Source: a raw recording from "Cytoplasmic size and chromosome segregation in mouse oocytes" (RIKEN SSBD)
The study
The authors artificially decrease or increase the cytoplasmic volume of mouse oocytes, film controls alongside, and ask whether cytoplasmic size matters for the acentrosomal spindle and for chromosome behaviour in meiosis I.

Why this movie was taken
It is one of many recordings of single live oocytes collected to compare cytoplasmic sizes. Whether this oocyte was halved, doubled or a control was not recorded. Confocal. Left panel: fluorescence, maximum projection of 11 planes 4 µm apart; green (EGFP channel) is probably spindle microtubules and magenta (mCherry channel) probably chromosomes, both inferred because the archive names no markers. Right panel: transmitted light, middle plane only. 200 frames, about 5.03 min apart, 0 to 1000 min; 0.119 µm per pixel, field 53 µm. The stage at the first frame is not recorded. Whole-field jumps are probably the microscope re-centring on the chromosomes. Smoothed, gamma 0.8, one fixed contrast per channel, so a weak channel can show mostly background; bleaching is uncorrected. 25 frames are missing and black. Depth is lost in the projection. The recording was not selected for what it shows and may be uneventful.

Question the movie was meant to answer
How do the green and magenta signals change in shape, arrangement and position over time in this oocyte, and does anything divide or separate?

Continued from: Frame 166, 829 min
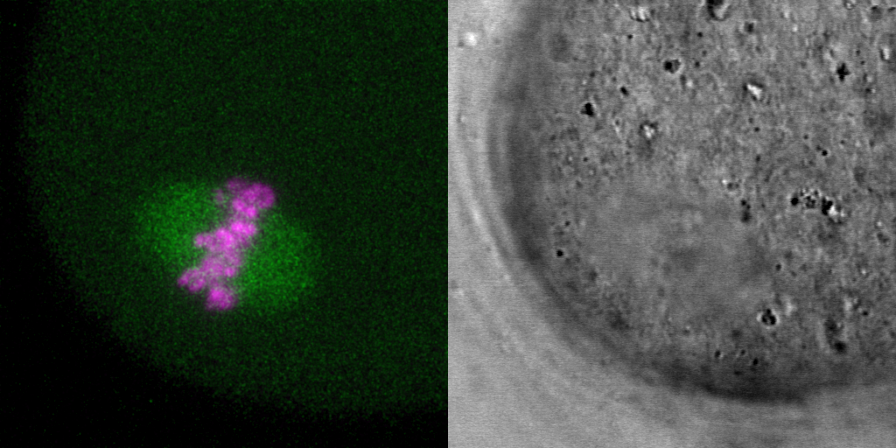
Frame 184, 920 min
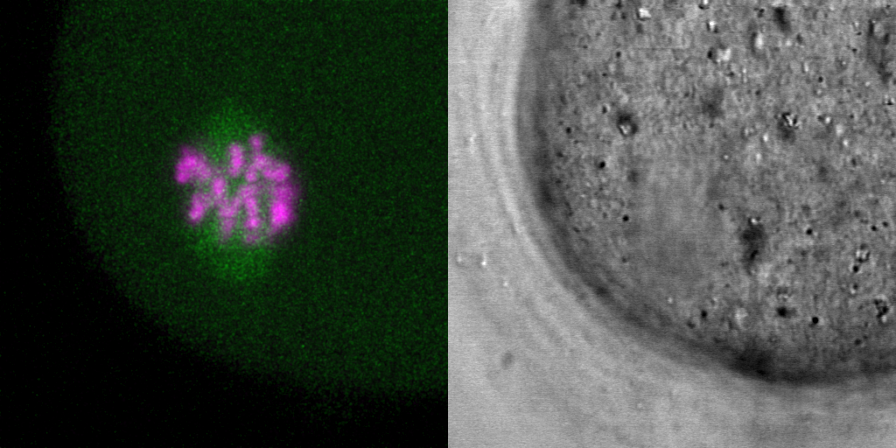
The oocyte remains in meiosis II, and its spindle swings round and tilts in depth, spreading the chromosome view without any separation of sister sets. The belt is about 6 to 7 µm deep at 859 to 869 min. At 874 min microtubules still extend on both sides in a nearly side-on spindle about 21 µm long, yet rod-like chromosomes project toward the poles, one by about 4 µm. Tilt alone explains this poorly, so a few chromosomes probably left the plate briefly through unstable kinetochore attachments or weak congression forces, and a stable metaphase II plate is not established.

From 884 min the chromosomes spread into separate rods, many aligned with the spindle axis, covering about 14 by 11 µm at 920 min. Pole-to-pole length falls meanwhile from about 21 to 16 µm at 899 to 915 min and recovers to 20 µm at 920 min. Tilt of up to roughly 40° would account for that shortening and for much of the spread, although some loosening could coexist.

The axis swings by about 95° from 829 min, passing nearly perpendicular to the nearest lateral cortex at 905 min. The spindle centre comes within about 13 µm of the oocyte's outline at 879 to 915 min and is back at 17 to 18 µm by 920 min. The focal plane remains well off the equator, so the cortex above or below may be much nearer. Whole-oocyte rotation could explain these swings.

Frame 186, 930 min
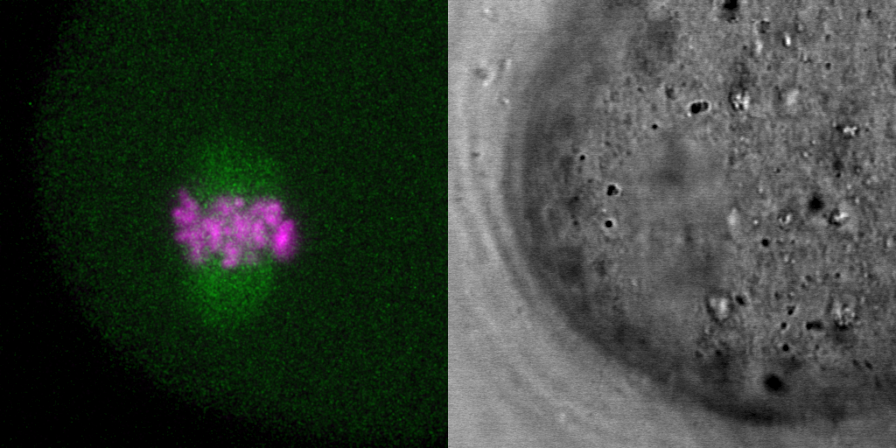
The oocyte still holds a bipolar meiosis II spindle, and its chromosomes return within 10 min to a compact but ragged belt, with no sister sets separating. The belt narrows from about 11 to 8 µm deep by 925 min and stays there at 930 min, and chromosomes that were separate rods now overlap. Microtubule caps become more exposed on both sides, and the spindle lengthens in projection from about 20 to 22 µm.

Reduced tilt in depth probably explains most of this, because a turn of about 25° back toward side-on would both lengthen the spindle and narrow its disc-shaped plate. The organelles in focus change almost completely too, consistent with oocyte rotation or refocusing. Real congression may still contribute, and chromosomes projecting at the belt's edges keep full metaphase II alignment unproven.

The spindle centre is about 19 µm inside the oocyte's outline seen from above. The in-focus section is now about 10 µm smaller in radius than that outline, so the spindle is probably well off the equator and could lie within several micrometres of cortex above or below.

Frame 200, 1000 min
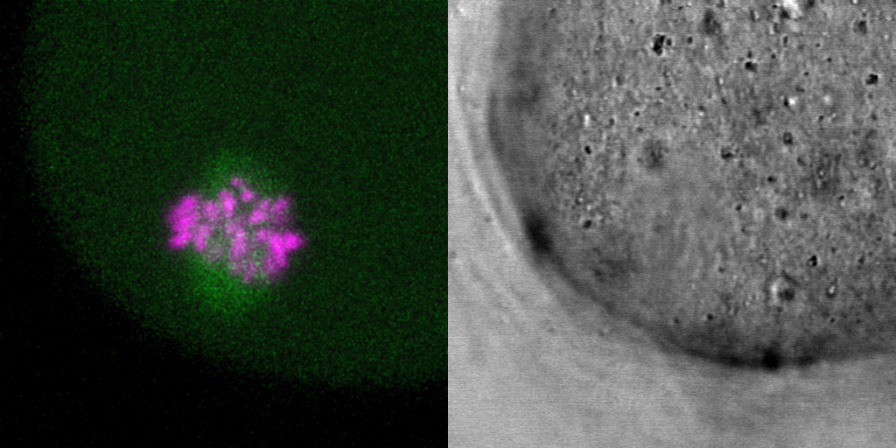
The oocyte ends the recording in meiosis II with a bipolar spindle and no separation of sister sets, consistent with cytostatic arrest in an unfertilized egg, though a stable metaphase II plate is still unproven. The chromosome belt stays ragged but compact, about 8 µm deep, through 950 min and turns oblique by roughly 30° by 965 min. It then opens, covering about 14 by 10 µm at 1000 min, with individual rods resolved and microtubules still capping both sides.

Pole-to-pole length meanwhile falls from about 22 to 19 µm. A tilt near 30° would explain both that shortening and the wider plate; some chromosome misalignment could coexist. Faint streaks in the organelle-poor spindle region are probably microtubule bundles.

The spindle centre varies between about 15 and 19 µm inside the oocyte's outline without a steady approach. The focal plane through it stays some 6 to 10 µm smaller in radius than the outline, so the nearest cortex is probably above or below, perhaps 4 to 8 µm away, and cortical anchoring cannot be excluded. Only meiosis I chromosome separation was seen in this movie.

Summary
Without centrioles, this mouse oocyte used chromosomes and probably MTOCs to organize microtubules into spindles. It began in prophase I with an intact nucleus, which broke down between 30 and 35 min as CDK1 presumably became active. Chromosomes spread over a growing microtubule ball by 131 min. This became a bipolar spindle by about 191–236 min, although repeated tilting obscured alignment. From 467 to 497 min stretched bivalents lined up in a belt that thinned to about 8 µm. Anaphase I began between 497 and 503 min, probably after APC/C freed separase to cleave arm cohesin, and the cortex bulged by 508 min. The sets separated to about 34 µm by 553 min while the midzone narrowed into an hourglass. The distal set came to lie in a separate pale lobe, the probable first polar body, and the last microtubule thread to it faded between 593 and 598 min; abscission was never proven. The retained chromosomes formed a new microtubule ball by 618 min without an intervening nucleus, then a meiosis II spindle by about 638 min. It turned and remained bipolar to 1000 min, consistent with cytostatic arrest.

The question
The movie answers the descriptive question clearly for the main sequence. Chromosomes passed from a perinucleolar rim (0 min) to a belt of stretched bivalents (477–497 min), then to two sets linked by a narrowing midzone (508–593 min), and finally to a second bipolar spindle (704–1000 min). Homologues presumably separated once; no sister sets separated. Polar-body formation is well supported at 553–598 min, but complete cytoplasmic division is not. Alignment, spindle migration and chromosome counts are only partly answered because projection hides depth and the oocyte may have rotated. Whether cytoplasmic size matters is not answered. This oocyte is about 69 µm across, close to the 70–80 µm usual for mouse oocytes (PMC4728387), has one nucleus and keeps its zona pellucida. That fits an unmanipulated control but does not prove it.

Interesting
First, polar-body chromosomes stayed individualized and gathered microtubules during 618–673 min, alongside the oocyte's. Sibling recordings show this too, so it is not peculiar to this cell. The polar body may retain CDK1 activity and tubulin, or still share cytoplasm. I am confident of the arrangement, not its cause; photobleaching across the neck and a CDK1 sensor would distinguish these.

Second, the cortex first bulged next to one chromosome set, within about 5 min of homologue separation, yet the other set ended in the polar body. The first bulge shrank to a chromosome-free lobe about 10 µm across that looked detached by 598 min. CDK1 loss drives actin-dependent protrusion in other mouse oocytes (PMC6168559), and an unstable spindle angle may have let the wrong patch protrude first. A small chromosome-free fragment also appears beside the polar body in a smaller sibling oocyte. Confidence is moderate, because the oocyte may have rotated between frames; full-volume imaging of membrane, F-actin and myosin would test it.

Third, the meiosis II spindle seems far from the cortex, 13–19 µm inside the outline from 688 min, but the focal plane through it is smaller than the oocyte's outline. It probably lay off the equator, perhaps 4–10 µm from cortex above or below. Repeated swings of its axis could be loose anchoring or whole-oocyte rotation. Confidence is moderate for the off-equator position and low for anchoring; a full-depth stack with a cortical marker would settle both.

